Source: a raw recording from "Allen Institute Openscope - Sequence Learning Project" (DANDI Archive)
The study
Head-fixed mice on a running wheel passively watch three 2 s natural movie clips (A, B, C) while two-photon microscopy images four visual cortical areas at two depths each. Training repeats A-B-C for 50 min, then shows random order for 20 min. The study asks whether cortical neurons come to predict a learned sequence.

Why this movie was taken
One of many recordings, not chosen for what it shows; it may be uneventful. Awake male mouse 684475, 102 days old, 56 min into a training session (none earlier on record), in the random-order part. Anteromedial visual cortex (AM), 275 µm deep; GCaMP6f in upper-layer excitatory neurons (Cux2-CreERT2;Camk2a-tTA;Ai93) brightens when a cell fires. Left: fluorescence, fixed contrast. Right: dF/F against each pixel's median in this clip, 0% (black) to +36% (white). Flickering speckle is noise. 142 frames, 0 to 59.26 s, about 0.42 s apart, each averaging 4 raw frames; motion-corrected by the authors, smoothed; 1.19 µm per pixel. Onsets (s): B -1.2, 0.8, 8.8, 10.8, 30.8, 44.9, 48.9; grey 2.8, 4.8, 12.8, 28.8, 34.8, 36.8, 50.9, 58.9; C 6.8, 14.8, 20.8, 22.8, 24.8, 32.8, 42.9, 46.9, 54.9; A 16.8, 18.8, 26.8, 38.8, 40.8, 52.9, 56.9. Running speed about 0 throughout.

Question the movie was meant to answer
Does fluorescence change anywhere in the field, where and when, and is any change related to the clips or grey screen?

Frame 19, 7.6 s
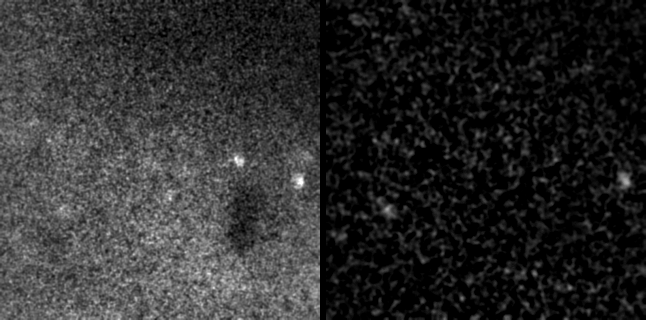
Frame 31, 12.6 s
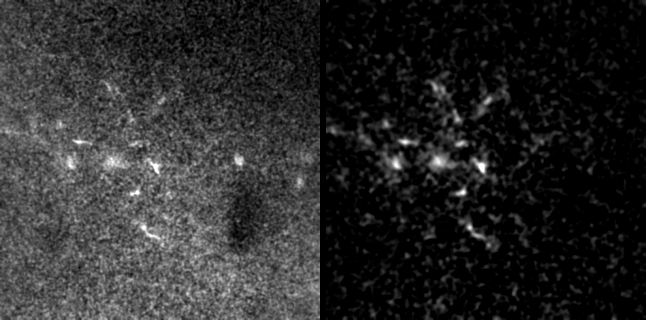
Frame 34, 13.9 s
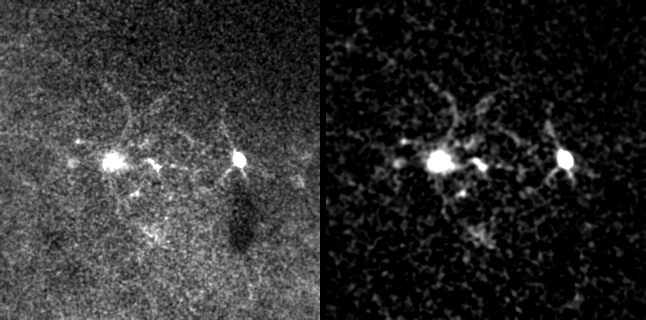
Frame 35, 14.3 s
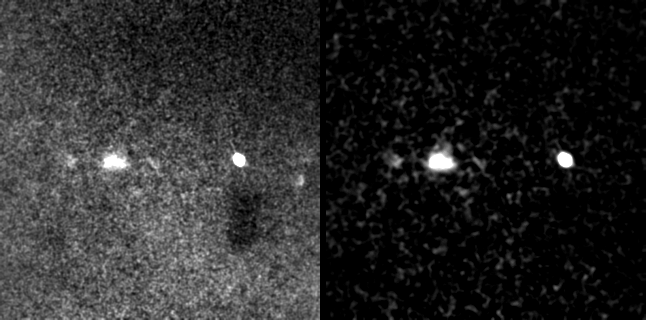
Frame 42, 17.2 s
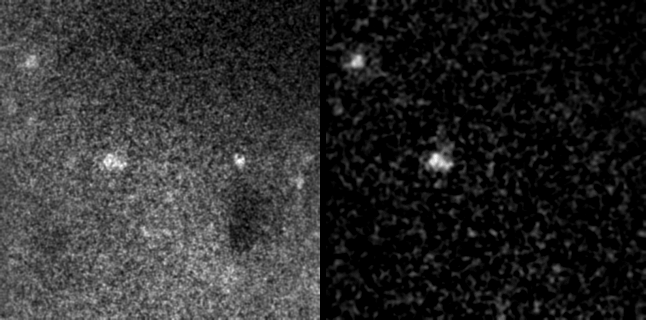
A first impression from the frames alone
The strong somatic bursts follow B-to-grey changes, where trained C is missing; when C follows B, the event is small or absent. Seen: all three B-to-grey changes (2.8, 12.8, 50.9 s) are accompanied by a clear burst in at least one of two cells: the vessel cell at 3.4 s, both cells at 13.0-13.9 s, and the central cell at 50.9-51.7 s. The central cell's firing is already visible at 12.6 s and around 50.9 s, as B ends, and builds into a saturated soma during grey. After the B-to-C change at 46.9 s the same cell shows only a faint tree, gone by 47.5 s. The B-to-C change at 32.8 s evokes nothing. A-to-grey (28.8 s), C-to-grey (34.8 s) and grey-to-grey (4.8, 36.8 s) changes evoke no comparable burst. Background: training paired B with C. Inference: firing late in B could anticipate C, be cut short when C arrives and grow when C is omitted. A B-offset response, the luminance step at B-to-grey, or chance would also fit. Only five relevant transitions exist, the responding cell differs, and the rule was chosen after viewing.

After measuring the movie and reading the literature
Brain-cell bursts near the end of clip B
In one minute of mouse visual-cortex imaging, two brain cells flashed more strongly when clip B gave way to a blank screen than to the learned clip C, but there were only five such changes, a neighbouring cell did the opposite, and across five recordings cells began firing at least as often when C did follow, so this is not evidence that the brain was expecting C.

The tests that matter most cannot be run: the full random block, and the same cells before training. The one that can be run on other movies came out against the claim. Over five random-order movies, cells start to fire near 10 B-to-C changes 18 times (8.0 expected, P = 0.004) and near 11 B-to-grey changes 13 times (8.7 expected, P = 0.12). An omission of C predicts the reverse.

The flashes themselves are real. The central AM neuron rises to 49% and 45% after two of three B-to-grey changes, against 3% noise, and to 15% for one frame at one of two B-to-C changes. The small cell by the vessel rises to 13.5% and 21% after two of three. Only one change engages both. The image moves at most 0.42 px. The soma is clipped, but in four dendrite patches the B-to-C event is again smaller.

Taken as a fixed pair, the two cells fit B-to-grey better than chance (P = 0.0008). Allowing for the choice of pair and transition, P is about 0.2; against B-to-C it is 0.10, the least that three against two can give. A neighbouring cell does the opposite, 38% at a B-to-C change and 4% at the next B-to-grey change. That cell is no clean B cell either, since three days later it also fires at A-to-grey. When C arrives at 14.8 s the central dendrites light again, so C did not cut that burst short.

Three days later the same field shows the vessel cell at one of three B-to-grey changes and once in a second grey; the central cell is silent. In the fixed-order movie both are silent all minute.

What is left is a tentative tendency for cells to fire near the end of B, 33 of 160 onsets against 21.9 expected (P = 0.012, uncorrected), not seen at the ends of A, C or grey. Without the main movie P is 0.066, and one mouse shows the reverse. Late image content, an offset response and the next stimulus were not separated; frames average 0.42 s.

The nearest paper opened, PMC10849505, reports omission activity and cells active soon after grey onset in V1. PMC11787536 found excitatory cells mostly indifferent to omissions, and PMC8397750 describes sparse, unreliable movie episodes. A 59 s excerpt with five changes is enough to produce such a rule by chance. I put anticipation of C at 4%. No result from this dataset was found in print.

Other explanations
(1) Grey-driven response of the vessel cell: 4 of 4 bursts over two days begin in grey. Against: it fails at 3 of 6 B>grey and 5 of 5 A/C>grey, and one burst starts in a second grey with no new edge. About 0.35 for that cell, inside the favoured family.
(2) Late-B or B-offset response: about 0.35 for the central cell. For: 3 of 3 central events near B's end. Against: it fails at 2.8 and 32.8 s and at every B end on the later day.
(3) Anticipation of C or omission signal: about 0.04. For: 2 cells order B>grey above B>C. Against: left cell opposite at 46.9 s; pooled onsets favour B>C (1.8 per change) over B>grey (1.2); dendrites re-light when C arrives; C did not reliably follow B in this block; no pre-training control.
(4) C suppresses a B-end burst without learning: about 0.08. For: one instance (46.9 s). Against: 15.13 s re-lighting after C onset, pooled B>C excess.
(5) Artefact of motion, running or processing: about 0.01 for the flashes. dF/F is taken against this clip's own median and soma peaks clip, which can distort size; averaging 4 raw frames blurs timing; a 59 s excerpt can by itself produce a chance rule with 3 against 2 changes, which is the favoured account of the contrast.

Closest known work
Nearest, PMC10849505 (opened, passages): V1 L2/3 two-photon, trained ABCD grating sequence. Same: extra activity in B-responsive cells when the next element is omitted, and a subpopulation active about 300 ms after grey onset, with grey-period activity largely unchanged by training. Differs: V1, 250 ms gratings, omission made by holding B on, many trials, pre-training baseline. Left as new here: only an AM, natural-clip anecdote in 2 cells, without a supported cause.
PMC11787536 (opened, passages): omissions replaced by grey; excitatory cells overall did not respond except at mid-depth in LM. Differs: task, flashed images, no AM.
PMC8397750 (opened, passages): V1 movie responses are sparse, well-timed but stochastic episodes with gain unstable across weeks; fits failures and the silent central cell later. Differs: V1, one 30 s clip, no sequence.
PMC12094227 (abstract opening only, a check, not opened): omitted images gave no discernible spiking response in visual cortical neurons; go/no-go task.
PMC9981605 (abstract opening only, a check, not opened): unexpected grating orientation enhances V1 encoding.

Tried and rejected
Motion and repeated frames rejected. Pooled two-cell rule: strong if the pair is taken as given (P = 0.0008), not after search correction (P = 0.18-0.22). B-end clustering in the main movie first looked extreme (9 of 22) but counted dendrites of one cell separately; cleaned, 6 of 18, P = 0.036. Mean population score in the main movie does favour B>grey (1.31) over B>C (0.66), but is reversed in rec_16014952 (0.46 vs 0.90) and rec_16015392 (0.10 vs 0.76); rec_16014721 has 0.36 vs 0.00 with one B>C. Same-cell test on later days. Added: pooled five-movie test with other clip ends as controls, and dendrite patches. Not possible here: full 20 min block, pre-training sessions, pupil or eye data.

